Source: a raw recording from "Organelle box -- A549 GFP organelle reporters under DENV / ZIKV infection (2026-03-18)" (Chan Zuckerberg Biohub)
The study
Live A549 human lung adenocarcinoma cells, each well carrying one GFP-tagged organelle marker, were imaged in 3D every 6 h on a spinning-disk confocal, uninfected or infected with Dengue or Zika virus. The collection allows organelles and cell shape to be compared across these conditions.

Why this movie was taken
It is one field of an uninfected control well (B3), one of 5 control fields with this marker; 8 Dengue and 8 Zika fields are the counterparts. Left: GFP-tagged VPS35, marking retromer/endosomes, as a maximum projection that may not span the cells' whole depth (gamma 0.7, fixed contrast; brightest parts can saturate). Right: label-free phase reconstructed from brightfield, one plane. Both panels show the same field, in grey. No channel reports infection, and no virus is expected here. There are 4 frames, at 0, 6, 12 and 18 h after the first; 2 had no cells in focus and are black. Scale 0.353 µm per pixel. There is no correction for bleaching, drift or focus, and cells can move, divide or detach unseen between frames. The field was not chosen for what it shows and may be uneventful.

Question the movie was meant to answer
Without virus, how are VPS35-GFP signal, cell shape and cell coverage arranged in the usable frames, and does anything differ between them?

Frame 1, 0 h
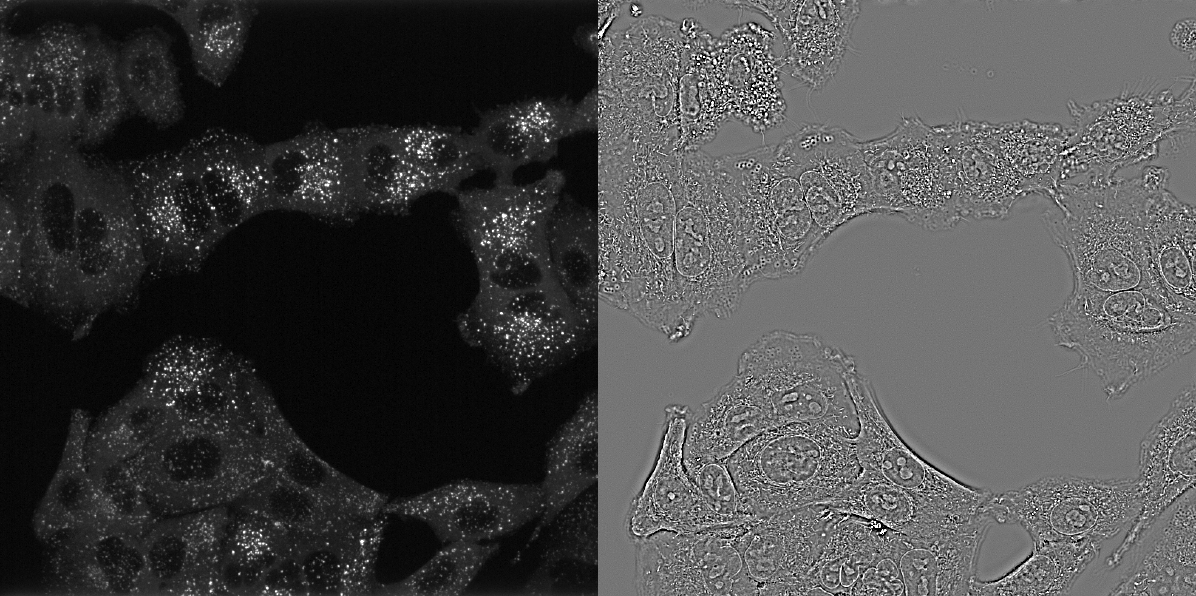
These A549 cells are sorting membrane cargo through endosomes. VPS35 is the core of retromer, which it forms with VPS26 and VPS29. From other work, the complex is recruited to endosomes by Rab7 and SNX3 (PMC6031384), where it helps return receptors to the Golgi or plasma membrane and spares them from lysosomal degradation. This uninfected well sets the baseline for asking whether Dengue or Zika virus alters that compartment or the cells' shape and coverage.

Both retromer pools are visible now: VPS35-GFP forms many discrete puncta, the membrane-bound pool, over a faint cytoplasmic haze that is probably unbound complex, while nuclei stay dark. In the strip of cells bridging two groups, puncta crowd to one side of the nucleus and thin out toward the margin, as expected if dynein gathers endosomes near the microtubule-organizing centre, which is unlabelled here. Many cells in the lower island have dimmer, more evenly spread puncta, though a few keep clusters. Their haze is about as strong as the strip's, so lower expression alone explains this poorly; less retromer per endosome, or endosomes outside the captured depth, fits better.

The cells are subconfluent, covering about 60% of the field, mostly spread and in contact, with clear nuclei and nucleoli in phase. In the upper part of the left group, a compact, granule-packed cell with a beaded edge and thin fibres carries only small, dim puncta; it may be freshly divided, poorly attached or stressed. Smooth concave edges elsewhere suggest contractile tension. Cell-free gaps on both sides of the strip leave room for migration and growth.

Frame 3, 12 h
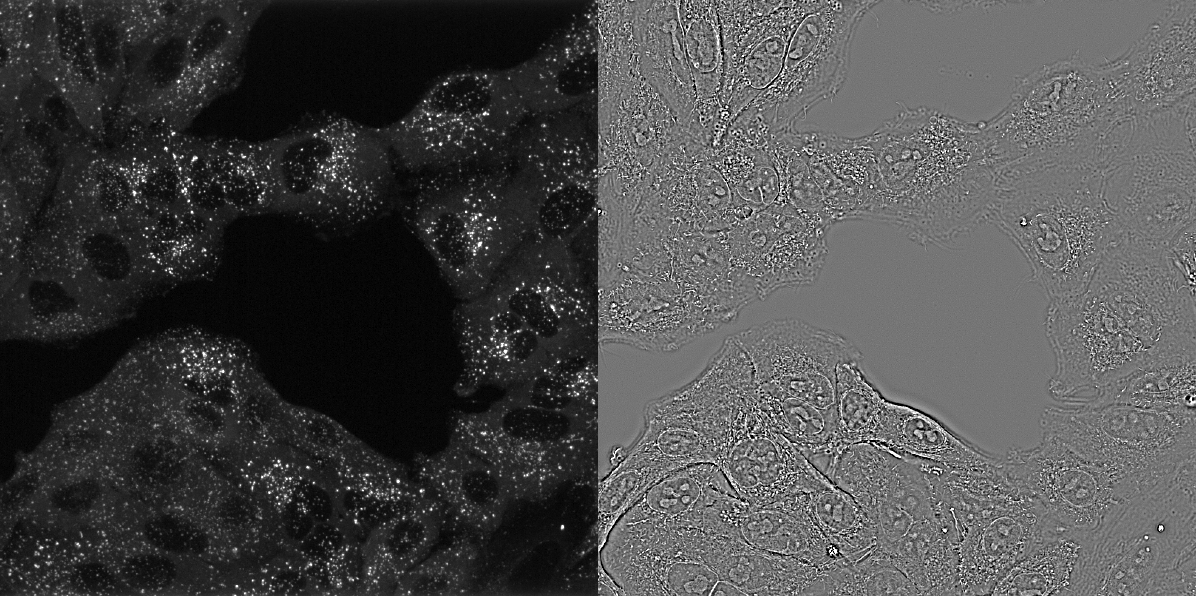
The A549 sheet has grown into open substrate, and separate groups have joined. Coverage has risen from about 61% to 77%. The right-hand cells now meet the lower island, closing the passage between them, and the channel beside the left group has roughly halved in width, while a central gap persists. Broad, thin margins at the gap suggest Rac/Arp2/3-driven lamellipodia pulling cells forward. Yet the nuclei in view also rise, from about 33 to about 46, so the covered area per nucleus has not grown. More cells in view, by division or by migration from outside the field, therefore probably account for most of the new coverage, and flattening for little. Which source dominates cannot be told with one usable frame after 12 h; no rounded mitotic cell is evident.

Retromer keeps its punctate, membrane-bound form over a cytosolic haze of unchanged strength. VPS35-GFP puncta still cluster beside nuclei in several gap-edge cells. In the lower island they are slightly denser, but were already close to evenly scattered and remain so, with a few clusters; different cells or captured depth could explain the small rise. Puncta over dark nuclei probably lie above or below them in projection. One right-hand cell appears to have several nuclear profiles, perhaps a lobed or multinucleate cell, or overlapping neighbours.

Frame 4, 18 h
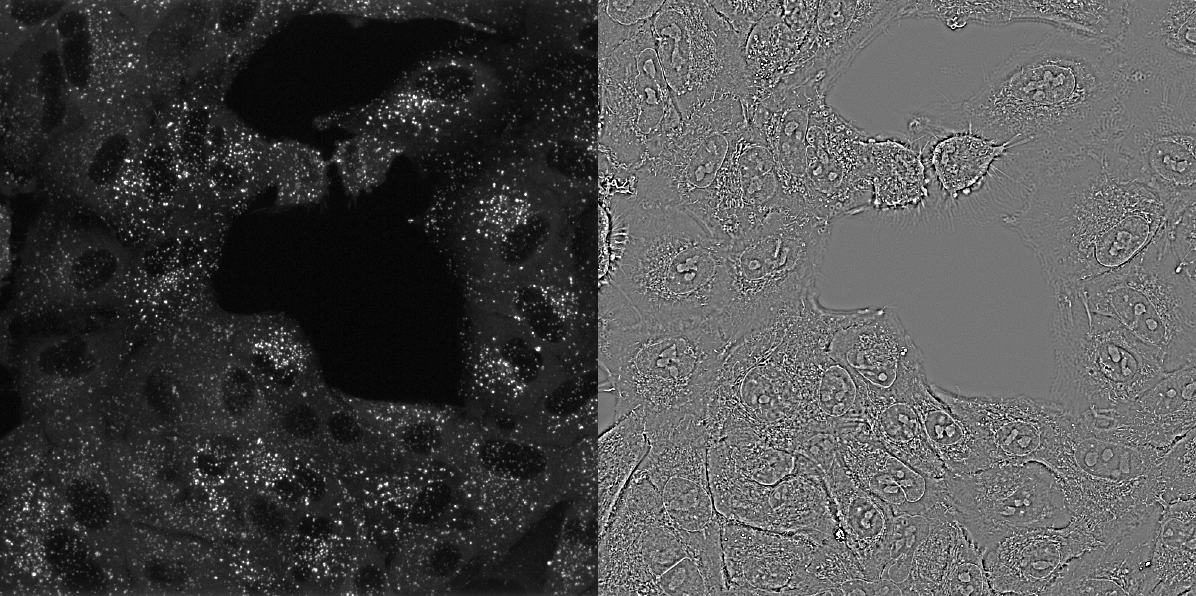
The cell bridging the two sides of the gap has probably just divided. Where one broad, spread cell with a single large nucleus lay at 12 h, two compact cells of similar size now face each other, joined by a thin VPS35-GFP-positive thread that fits a late cytokinetic bridge. The four nuclei beside it in the strip are still matched by four, so the pair looks like an added cell. Fine fibres radiate from both cells over the substrate the spread cell occupied, as expected of retraction fibres left when a mother rounds up, along which daughters usually respread (PMC7614879). Mitosis itself was not captured, so two neighbours pulling apart remains possible. Another compact, fibre-fringed cell sits at the field's left edge.

VPS35 puncta are scattered almost evenly through both cells instead of gathered beside a nucleus, and only faint, ill-defined dark patches hint at nuclei. In U2OS cells, RAB5 endosomes gather at the spindle poles before mitosis and redistribute through the spindle (PMC6163544), so endosome layout does change with division; rounding in projection could also contribute. Other gap-edge cells keep juxtanuclear clusters.

The left group and lower island have now merged, closing their channel, and the remaining gaps are smaller. Coverage reaches about 85%, yet nuclei in view number about 47, hardly more than at 12 h, so spreading probably supplied much of this gain. Control cells already vary in retromer layout and shape without virus.

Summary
Retromer, built around VPS35, cycles between cytosol and endosomes, where it sorts receptors back to the Golgi or plasma membrane. In these uninfected A549 cells, both pools persist throughout: VPS35-GFP puncta over a faint haze, with mostly dark nuclei. At 0 h, cells form separate groups around two gaps divided by a strip of cells. Puncta crowd beside nuclei in the strip, but are dimmer and more evenly spread in much of the lower island. By 12 h, broad thin margins have advanced, the right-hand cells have met the island, and about 46 nuclei are in view instead of 33. By 18 h, the left group has also merged with the island, and both gaps are smaller. Between them, two compact cells with dispersed puncta replace one spread cell, probably after division. Added cells probably account for most early coverage and spreading for much of the later gain, while retromer stays on endosomes, its layout varying with cell state.

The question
The movie answers this well for coverage and partly for the rest. Cells are readable at 0, 12 and 18 h; only the 6 h view is black, so the background's "2" probably names that frame instead of counting two. Coverage rises from about 61% to 77% to 85%, and rises similarly in two other fields of this well, which may overlap. Most cells stay flat and spread. VPS35-GFP stays punctate, clustered beside nuclei in some cells and scattered in others, with a steady haze and nearly steady puncta per covered area (63, 70 and 70 per 1,000 µm²). Compact, fibre-fringed cells at 18 h are the main shape difference, although one compact, granular cell was present at 0 h. One uncorrected field cannot rule out small brightness changes or represent the other controls.

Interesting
1. The compact pair at 18 h has dispersed puncta and a thin connecting thread. Retromer endosomes may scatter during division and cluster again in G1. Division is probable, but two neighbours pulling apart would look similar. Imaging every 5–10 min with DNA and midbody markers would decide, and would show when clusters form.

2. Neighbouring cells differ strongly in juxtanuclear clustering, and several gap-edge cells keep clusters at 18 h. At 0 h the dim-puncta island has about the same haze as the clustered strip, which argues against expression alone; edge position or cell cycle could set it. Measure puncta-to-centrosome distance against edge distance and total GFP, then perturb dynein. Viral comparisons should match density.

3. Groups merge elsewhere, yet the strip between the gaps is reduced to a thread by 18 h. It had not thinned between 0 and 12 h, so rounding and division of its bridging cell explain this more simply than steady tension from both sides. Whether the daughters respread and restore the link, or the gaps fuse, would test this; confidence is low from one site.

